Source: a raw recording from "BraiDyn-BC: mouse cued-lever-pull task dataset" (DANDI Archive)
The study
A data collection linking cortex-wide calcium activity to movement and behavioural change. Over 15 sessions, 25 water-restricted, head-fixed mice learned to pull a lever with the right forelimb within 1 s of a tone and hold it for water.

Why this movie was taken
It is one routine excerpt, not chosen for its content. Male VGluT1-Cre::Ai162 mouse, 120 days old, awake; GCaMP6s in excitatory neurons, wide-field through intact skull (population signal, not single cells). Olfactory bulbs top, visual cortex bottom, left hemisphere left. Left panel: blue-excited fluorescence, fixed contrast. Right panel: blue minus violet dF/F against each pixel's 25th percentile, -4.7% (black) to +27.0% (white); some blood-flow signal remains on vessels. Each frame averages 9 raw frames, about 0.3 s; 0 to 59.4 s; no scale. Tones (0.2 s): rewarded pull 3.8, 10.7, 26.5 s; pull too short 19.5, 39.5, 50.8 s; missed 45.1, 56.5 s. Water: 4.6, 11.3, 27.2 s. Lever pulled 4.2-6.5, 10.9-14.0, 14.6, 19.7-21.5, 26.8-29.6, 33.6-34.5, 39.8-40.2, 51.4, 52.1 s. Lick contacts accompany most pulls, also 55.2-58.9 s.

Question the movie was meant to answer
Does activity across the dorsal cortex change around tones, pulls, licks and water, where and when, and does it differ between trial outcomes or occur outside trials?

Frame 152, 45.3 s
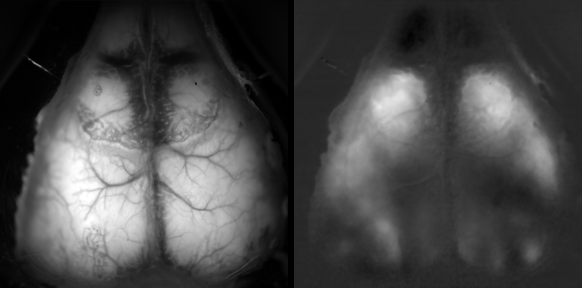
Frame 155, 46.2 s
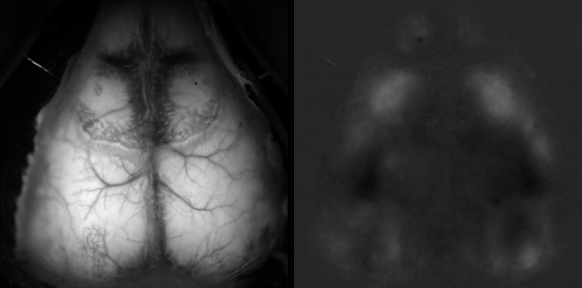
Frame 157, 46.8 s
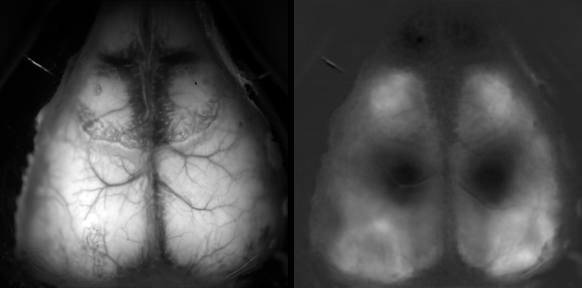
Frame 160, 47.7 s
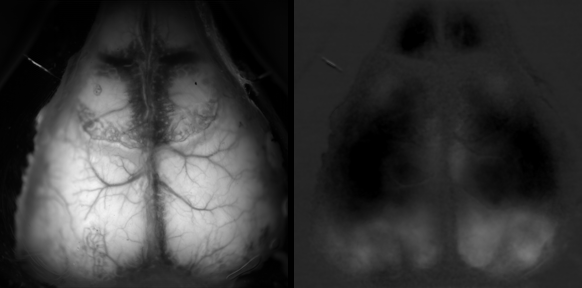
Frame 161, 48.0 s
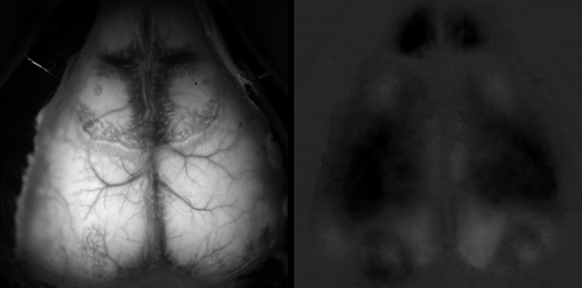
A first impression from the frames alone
The missed-trial frontal surge may be the first beat of a four-peak cycle whose lead moves from front to back. The notes count three surges (46.8, 48.3, 50.1 s). The frontal-lateral surge at 45.3 s fits the same spacing, giving intervals of about 1.5, 1.5 and 1.8 s. Emphasis changes across the peaks: almost purely frontal-lateral at 45.3 s, frontal plus visual at 46.8 and 48.3 s, then visual-dominant at 50.1 s with frontal cortex peaking later (50.4 s in the notes). Deep low states separate the later peaks. Body load was only 0.2-0.4 times average, and no pull or lick was logged. I infer that the tone could have started or phase-reset a slow network cycle when the mouse did not respond, with the leading area rotating. Frontal activity was already rising before the tone, so spontaneous onset, drowsiness or rhythmic facial movement remain possible. Four peaks in one epoch do not establish a rhythm.

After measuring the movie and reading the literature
Four brief cortical surges after one missed tone
After one of two ignored tones in this minute, a nearly motionless mouse showed four brief surges of cortical activity about 1.5 to 2 seconds apart, but much the same surge patterns also appear away from tones, so this clip gives no good evidence that the tone started a brain rhythm.

The tests that would decide the cause could not be run here: other missed tones, 30 Hz frames, pupil and face video. Of the tests that could, the rotating lead came out against the claim, regularity and tone locking are weak, and the sequence follows one of two missed tones.

The surges themselves are real. After the ignored tone at 45.1 s, frontal cortex peaks at 45.3, 46.8, 48.3 and 50.4 s (20, 13, 11, 13.5%), and visual cortex at 46.8, 48.3 and 50.1 s (13, 18, 19%), in both hemispheres. They appear in raw blue fluorescence, without meaningful motion or repeated frames. Averaging to 0.3 s blurs their order but would not create them. Display clipping hides trough depth.

The lead does not rotate from front to back. Peak 1 is frontal-lateral. At peak 2 visual cortex rises about 0.3 s before frontal cortex, peak 3 is simultaneous, and peak 4 runs visual, retrosplenial, frontal. Emphasis changes once, after peak 1.

Regularity is weak. Frontal intervals of 1.5, 1.5 and 2.1 s arise by chance with P 0.12-0.53; the tidier five-area mean gives 0.03-0.17. Slow power is unusually high, but a burst is not a clock.

The tone is not required for the maps. The peak-1 map recurs before a tone in this clip and in at least nine events in the mouse's tone-free rest movie (r up to 0.93). The peak-4 map appears at 24.3 s and three times on day 9 away from tones (r up to 0.97), but never in the rest movie. Visual-then-frontal order occurs once on day 9 before a tone; the rest movie's frontal surges lack a sharp visual lead. No other clip of this mouse has four such dense surges, so the sequence, unlike its parts, is unrepeated.

A tone contribution to peak 1 remains possible. The clip's largest frontal jump begins at the tone, though on a rise begun 0.7 s earlier; none of the other seven tones gives a similar jump, and one such coincidence in eight has P=0.33.

I favour a dense run of spontaneous cortical events in a still mouse. Whether it was drowsy or moving its face is inference. The nearest opened paper links stronger global low-frequency fluctuations to misses (PMC7758730), at 3-6 Hz and before the stimulus; bilateral ongoing activity (PMC6510533) and on/off slow-wave states (PMC9722264) are also known. The source passages I read do not analyse missed trials, and the authors report no epileptiform events. What is left as new is one example: four slow surges after one miss, in one mouse.

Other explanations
1. The tone evoked or boosted peak 1 only, later surges spontaneous (about 20-25%). For: half-rise 45.08 s and a 14.4-point one-frame jump at the 45.1 s tone. Against: frontal signal rising since 44.4 s (-0.8 to 6%); 0 of 7 other tones give a comparable jump; at least one coincidence in eight random times has P=0.33; the same map occurs without tones.
2. Tone-started or phase-reset cycle with rotating lead (about 3%). Against: 1 of 2 misses; lead does not rotate; weak regularity. The 56.5 s miss came during licking and already high visual activity, so it is a poor counter-example.
3. Small facial, whisker or eye movements drive each surge (about 40%, compatible with the main explanation). For: map A covers territory that includes orofacial cortex (established knowledge). Against: no licks, low load. Untested: no video here.
4. Drowsiness or awake slow waves (about 40%, overlaps). For: on/off alternation, stillness, a miss, dark olfactory bulbs at 47.4-48.3 s (the source says bulb and visual signals follow pupil size). Against: about 6 s long; pulling resumed at 51.4 s; and visual cortex, which the source also ties to pupil size, was strongly active while the bulbs were dark. Untested.
5. Transgenic epileptiform events (about 5%). Events above 10%, spaced with a 0.5-1 s refractory period, are known in some lines. Against: the authors report none in these animals; maps vary from surge to surge. Event width at 0.3 s bins cannot exclude brief events.
6. Motion, blood flow or frame artefact (<2%), apart from floor clipping.

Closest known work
Nearest: PMC7758730 (opened in passages), Jacobs et al. 2020. Same: wide-field imaging; global low-frequency fluctuations are stronger before Miss than Choice trials. Differs: 3-6 Hz power, before the stimulus, many trials. Left as new: one example of slower (about 0.6 Hz) discrete frontal and visual surges after one missed tone.
PMC6510533 (opened in passages), Shimaoka et al. 2019. Same: large bilateral ongoing multi-area activity in task mice, not affecting detection. Differs: no discrete frontal/visual train in the passages read.
PMC9722264 (opened in passages). Same: cortex-wide bursts alternating with silence, refractory periods, propagation; includes Emx1-Cre x Ai162. Differs: slow waves largely under anaesthesia or sedation and mostly front-to-back; here awake, and two of four peaks back-to-front.
PMC5604087 (opened in passages): epileptiform events in some GCaMP6 lines; differs as in rival 5.
PMC7758068 (not opened; abstract only): head-fixed mice often fall asleep, with stronger bilateral low-frequency blood-volume oscillations in NREM.

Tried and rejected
- Tests the claim needs: (a) repeat across missed tones: 1 of 2, others not available; (b) regularity beyond chance: weak; (c) rotating lead: came out against; (d) tone locking: 1 of 8 tones, P=0.33; (e) pupil and face video: cannot be run; (f) phase at 30 Hz: cannot be run.
- Surrogate band power was strongly significant but responds to any burst, so it is not evidence for a clock.
- Autocorrelation in the episode has a bump at 1.5-1.8 s (0.25-0.37), favouring rhythm, but from four cycles chosen afterwards. Before 44.4 s and in all five other movies, frontal and visual values at those lags are at most 0.01; the largest nearby is 0.11 at 1.2 s in mouse #129, visual.
- Front-to-back travel: rejected by half-rise times and frames; interpolation within 0.3 s bins is approximate.
- Limits: map matching across days used one fixed 3-5 px shift; ROIs in other mice were placed by eye; the r>0.75 cutoff was chosen once and not tuned; map A and B overlap partly in peaks 2 and 4 (the 50.4 s frame correlates 0.66 with A and 0.37 with B).

